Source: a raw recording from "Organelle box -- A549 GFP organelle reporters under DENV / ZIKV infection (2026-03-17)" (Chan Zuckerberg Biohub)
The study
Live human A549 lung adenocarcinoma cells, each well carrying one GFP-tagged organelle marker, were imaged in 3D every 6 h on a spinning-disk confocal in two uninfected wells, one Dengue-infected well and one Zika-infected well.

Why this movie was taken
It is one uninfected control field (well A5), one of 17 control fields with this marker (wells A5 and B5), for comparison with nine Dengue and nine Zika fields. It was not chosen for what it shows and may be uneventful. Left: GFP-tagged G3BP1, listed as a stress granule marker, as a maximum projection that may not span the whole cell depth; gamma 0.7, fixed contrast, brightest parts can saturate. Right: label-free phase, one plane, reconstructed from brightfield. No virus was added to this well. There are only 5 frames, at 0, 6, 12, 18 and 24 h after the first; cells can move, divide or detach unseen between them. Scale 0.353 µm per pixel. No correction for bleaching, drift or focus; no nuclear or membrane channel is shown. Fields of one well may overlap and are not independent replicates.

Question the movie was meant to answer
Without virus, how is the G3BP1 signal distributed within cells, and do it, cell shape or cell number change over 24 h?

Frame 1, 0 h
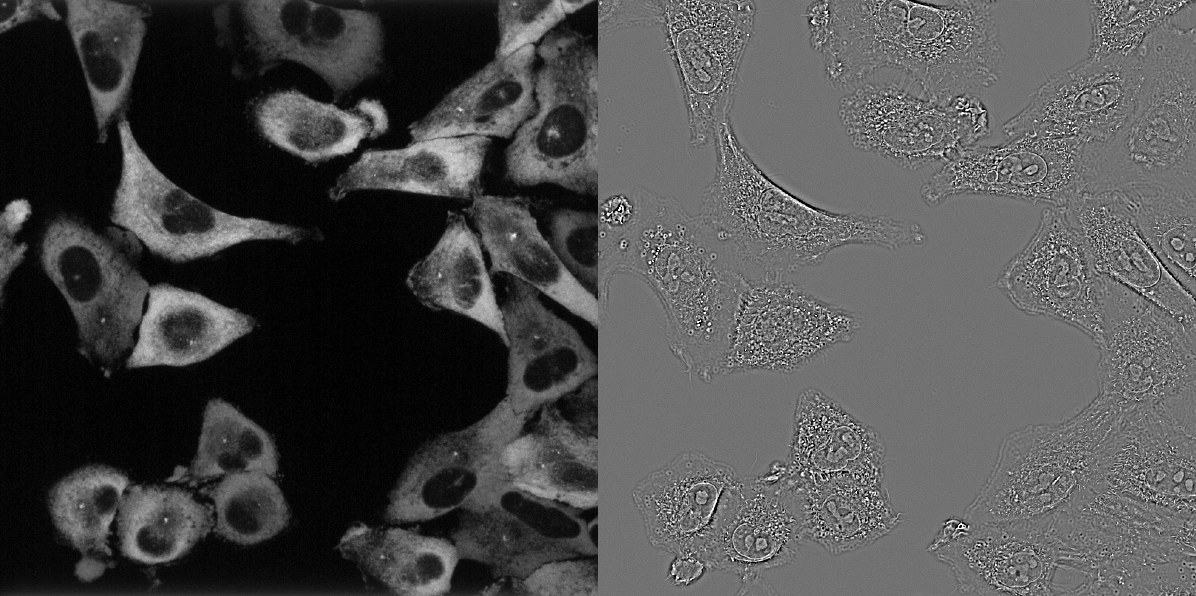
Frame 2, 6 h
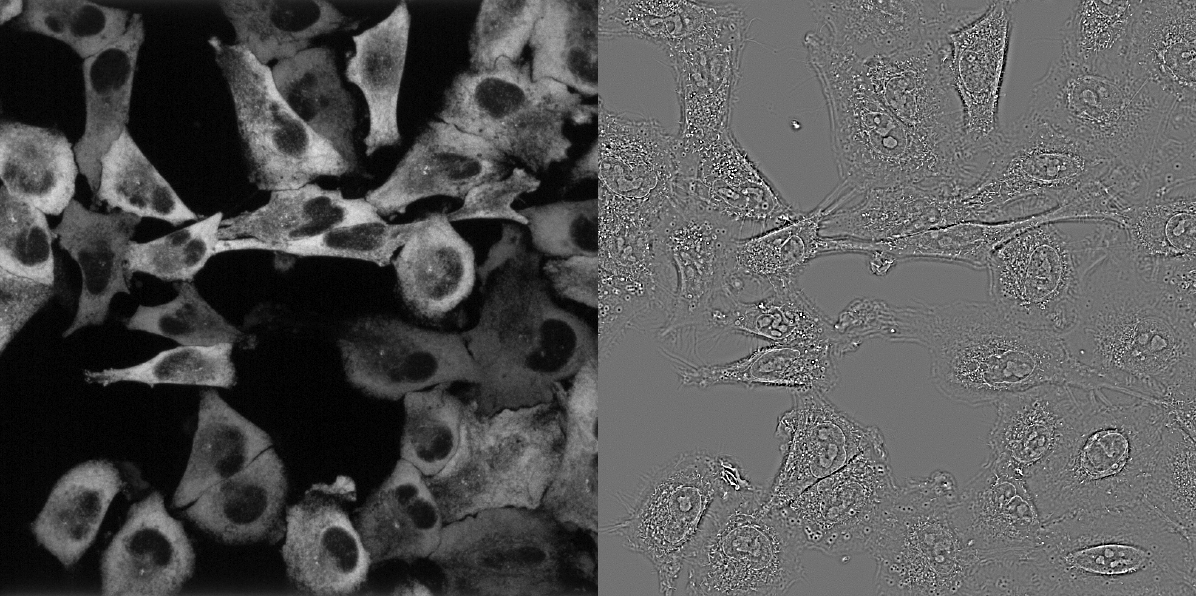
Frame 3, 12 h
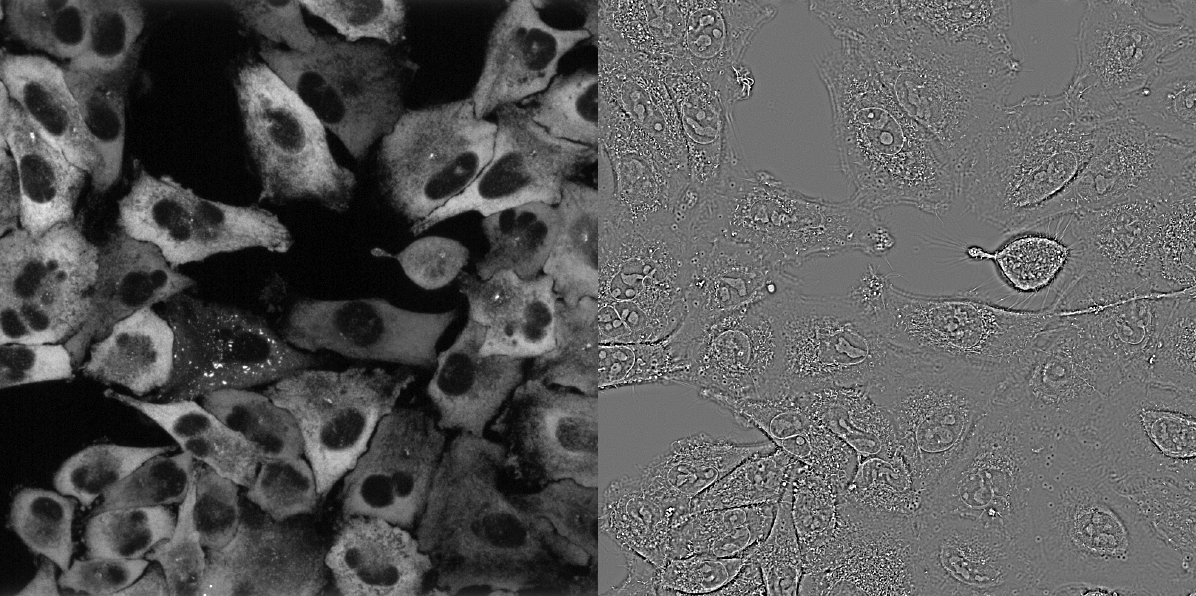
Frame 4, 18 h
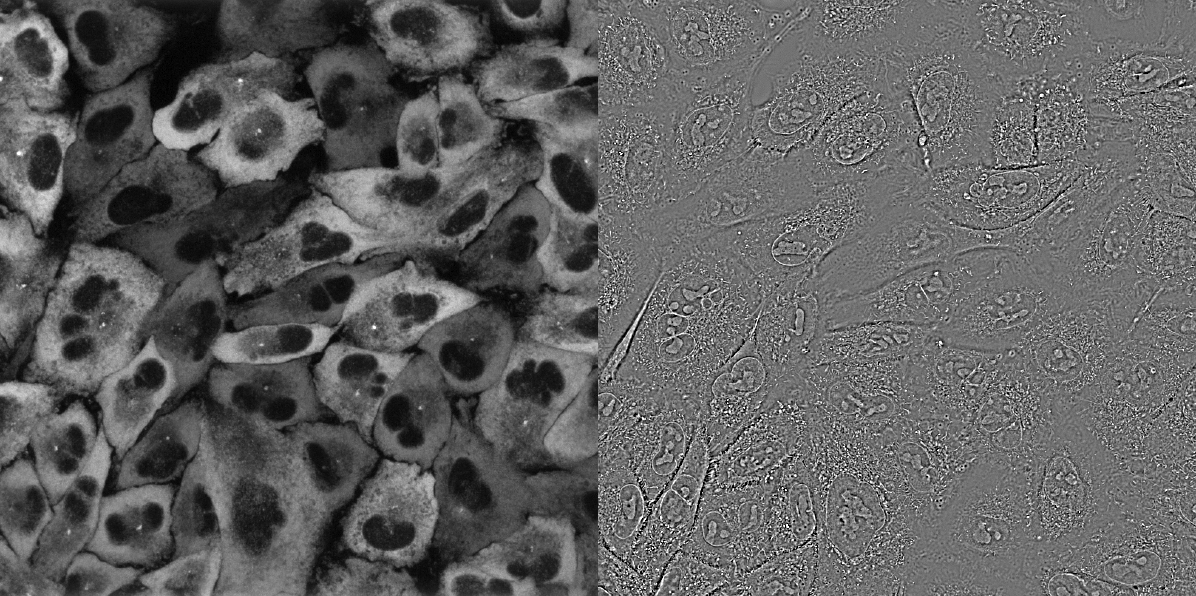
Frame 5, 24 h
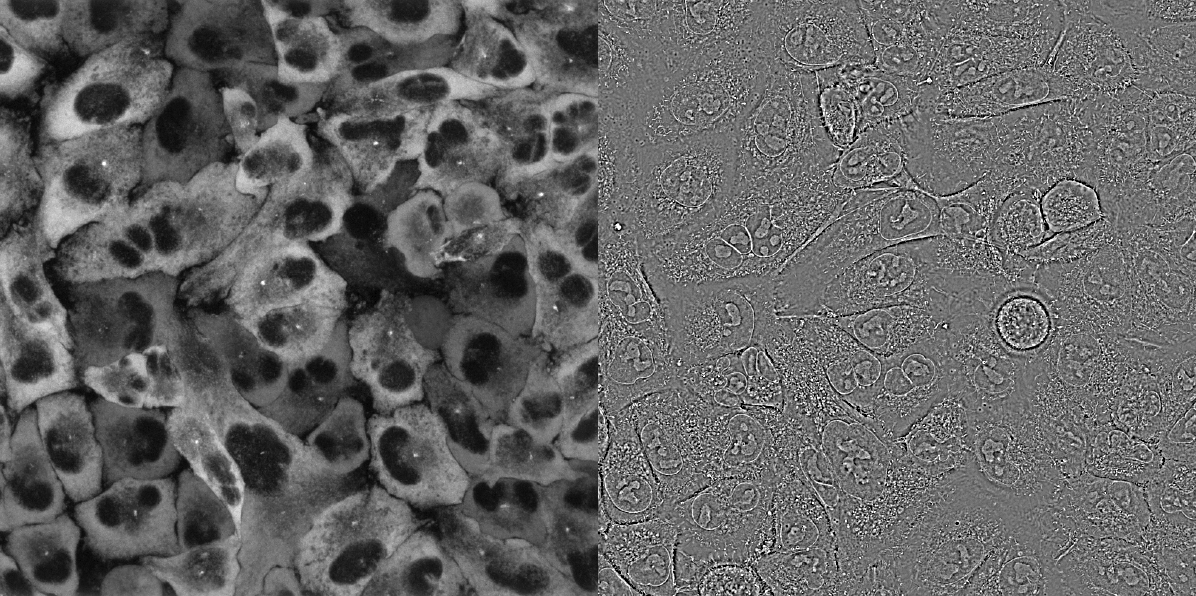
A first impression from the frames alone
One dim cell holds dozens of bright perinuclear G3BP1-channel puncta while touching neighbours stay diffuse. Seen: many bright, uneven puncta, some clumped or elongated, surround an intact nucleus in a cell whose remaining cytoplasm is much dimmer than its neighbours'. No other cell in the five frames looks like this. Known: stress can condense G3BP1 with mRNA into granules. Inference: this could be a cell-autonomous stress granule response, but the low diffuse signal and irregular puncta also fit a low expresser with autofluorescent lysosomes, or tagged protein cleared into aggregates. If real granules arise without virus, they set a false-positive rate for the infected wells.

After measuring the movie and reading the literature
One uninfected cell full of bright specks
In a virus-free dish, one dim cell among smooth-looking neighbours held about 70 bright green specks at 12 hours; it was the only such cell in 20 virus-free frames from four fields, and whether the specks are stress granules or something else cannot be tested with this movie.

G3BP1 is normally spread through the cytoplasm and gathers into granules when translation is blocked (established knowledge). In this virus-free field, 1 of roughly 44 cells at 12 h (counted by eye) departs from that pattern. It is a spread cell with an intact nucleus and nucleolus, and it holds 74 puncta, up to 13 times brighter than its own cytoplasm, some in clumps of several square micrometres. Its remaining cytoplasm is about two to five times dimmer than four neighbour patches. The first reader's description is confirmed.

It is the only such cell found in 20 control frames from four fields. A strict detector gave groups of 25 and 12 inside it and at most 10 elsewhere in controls, while reaching 38 in the Zika field and 28 in the Dengue field. A looser setting gave 44 here and 26 for the next control group, with edges and texture as false positives. Thirteen control fields were not opened. No comparable cell appears at this site at 6 or 18 h, so its history is unknown.

What the puncta are is untested: there is no lysosome marker, second granule marker or empty channel. The most likely reading is condensed or aggregated G3BP1 (about 50%). Three punctate cells from infected wells place 10-15% of their signal in puncta, against 19% here, and one is as dim overall. Dimness does not simply unmask hidden specks: none of 164 other dim control regions had eight or more puncta.

Several measurements cut the other way. Puncta hold too little signal to explain a cell at half the typical brightness, so it may simply express less. The clumps are uneven, as lysosomes or aggregates might be, and phase texture is slightly raised at them, though also in a Zika cell. Among dim regions of the infected movies only 1 of 59 was punctate, so punctate cells there are usually not this dim. Autofluorescent lysosomes in one unusual cell (about 28%) remain open.

The movie is a maximum projection, reduced in size, with gamma and saturation. These can fuse nearby puncta, so counts and shapes are approximate; they cannot create bright puncta in one cell among diffuse neighbours, and autocorrelation shows no ghost copies.

The record has no paper. The nearest opened work, A549 G3BP1-GFP cells, shows drug-induced granules (PMC12978184); the other relatives opened also have a trigger. What is left as new is one untreated example, not a rate.

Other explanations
1. Autofluorescent lysosomes or lipofuscin in a low expresser: about 28%. For: low diffuse signal, irregular clumped perinuclear bodies. Against: puncta reach saturation; no other dim control region shows them (0 of 164 with 8 or more). One unusual cell, such as an old or senescent one, could still carry such bodies; not excluded.
2. Tagged protein in autolysosomes, or swallowed debris: about 14%. For: clumped bodies, lost diffuse signal, debris nearby at 6-12 h. Against: an abstract states that GFP is efficiently degraded in mammalian lysosomes (PMC9385206). Phase texture is slightly higher at puncta than in the surrounding ring (27.0 against 22.8), which mildly favours organelles, but one Zika cell shows the same (59.2 against 48.7) and the Dengue cell does not (39.9 against 42.5).
3. Stray infected cell or signals from infected wells: about 4%. Against: separate well, 1 cell, none at 18-24 h.
4. Imaging artefact: under 4%. Autocorrelation of the puncta falls smoothly with no side peak, as in the Zika and Dengue cells, so ghosting or doubling by a shift is not supported.

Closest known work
Nearest opened: PMC12978184 (passages), A549 G3BP1-GFP knock-in live imaging; a cell counts as positive with at least three foci of 0.1 µm2 at twice background, which this cell meets approximately. Granules there are drug-induced (10.3% of cells still positive 4 h after washout); no spontaneous case found in the passages read. What is left as new: only one spontaneous example in an untreated cell.
PMC7008361 (passages): small punctate G3BP1 bodies in A549 after dsRNA through RNase L; more spherical, and triggered.
PMC8976915 (passages): many small G3BP1 foci induced by virus-free supernatant of infected cells; no virus in this well.
PMC10686833 (passages): G3BP1 granules on chemically damaged lysosomes; says G3BP can associate with lysosomes at rest.
PMC6613768 (passages): about 10% of Zika-infected Huh7 cells have TIA-1 foci; captions indicate mock-cell G3BP1 counts in Fig. 1C/E, not viewable here.
PMC11185092 (passage): G3BP1-GFP knock-in HCT116; no basal rate in the passage.
PMC9385206 (abstract only).

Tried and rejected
An absolute-threshold detector called texture in bright cells; replaced. Phase texture at puncta does not separate granules from organelles. Scan or motion artefact: 44% of larger puncta nearer horizontal, no autocorrelation side peak. Automated nucleus counts split lobed nuclei and the runs were incomplete, so no automated rate is given. Following the cell to 6 or 18 h failed. The dim-region detector found only 1 positive of 59 in infected movies, because most punctate infected cells are not dim enough for it; it therefore tests unmasking in dim cells, not punctate cells in general, and it speaks against a rule that punctate cells are always dim.

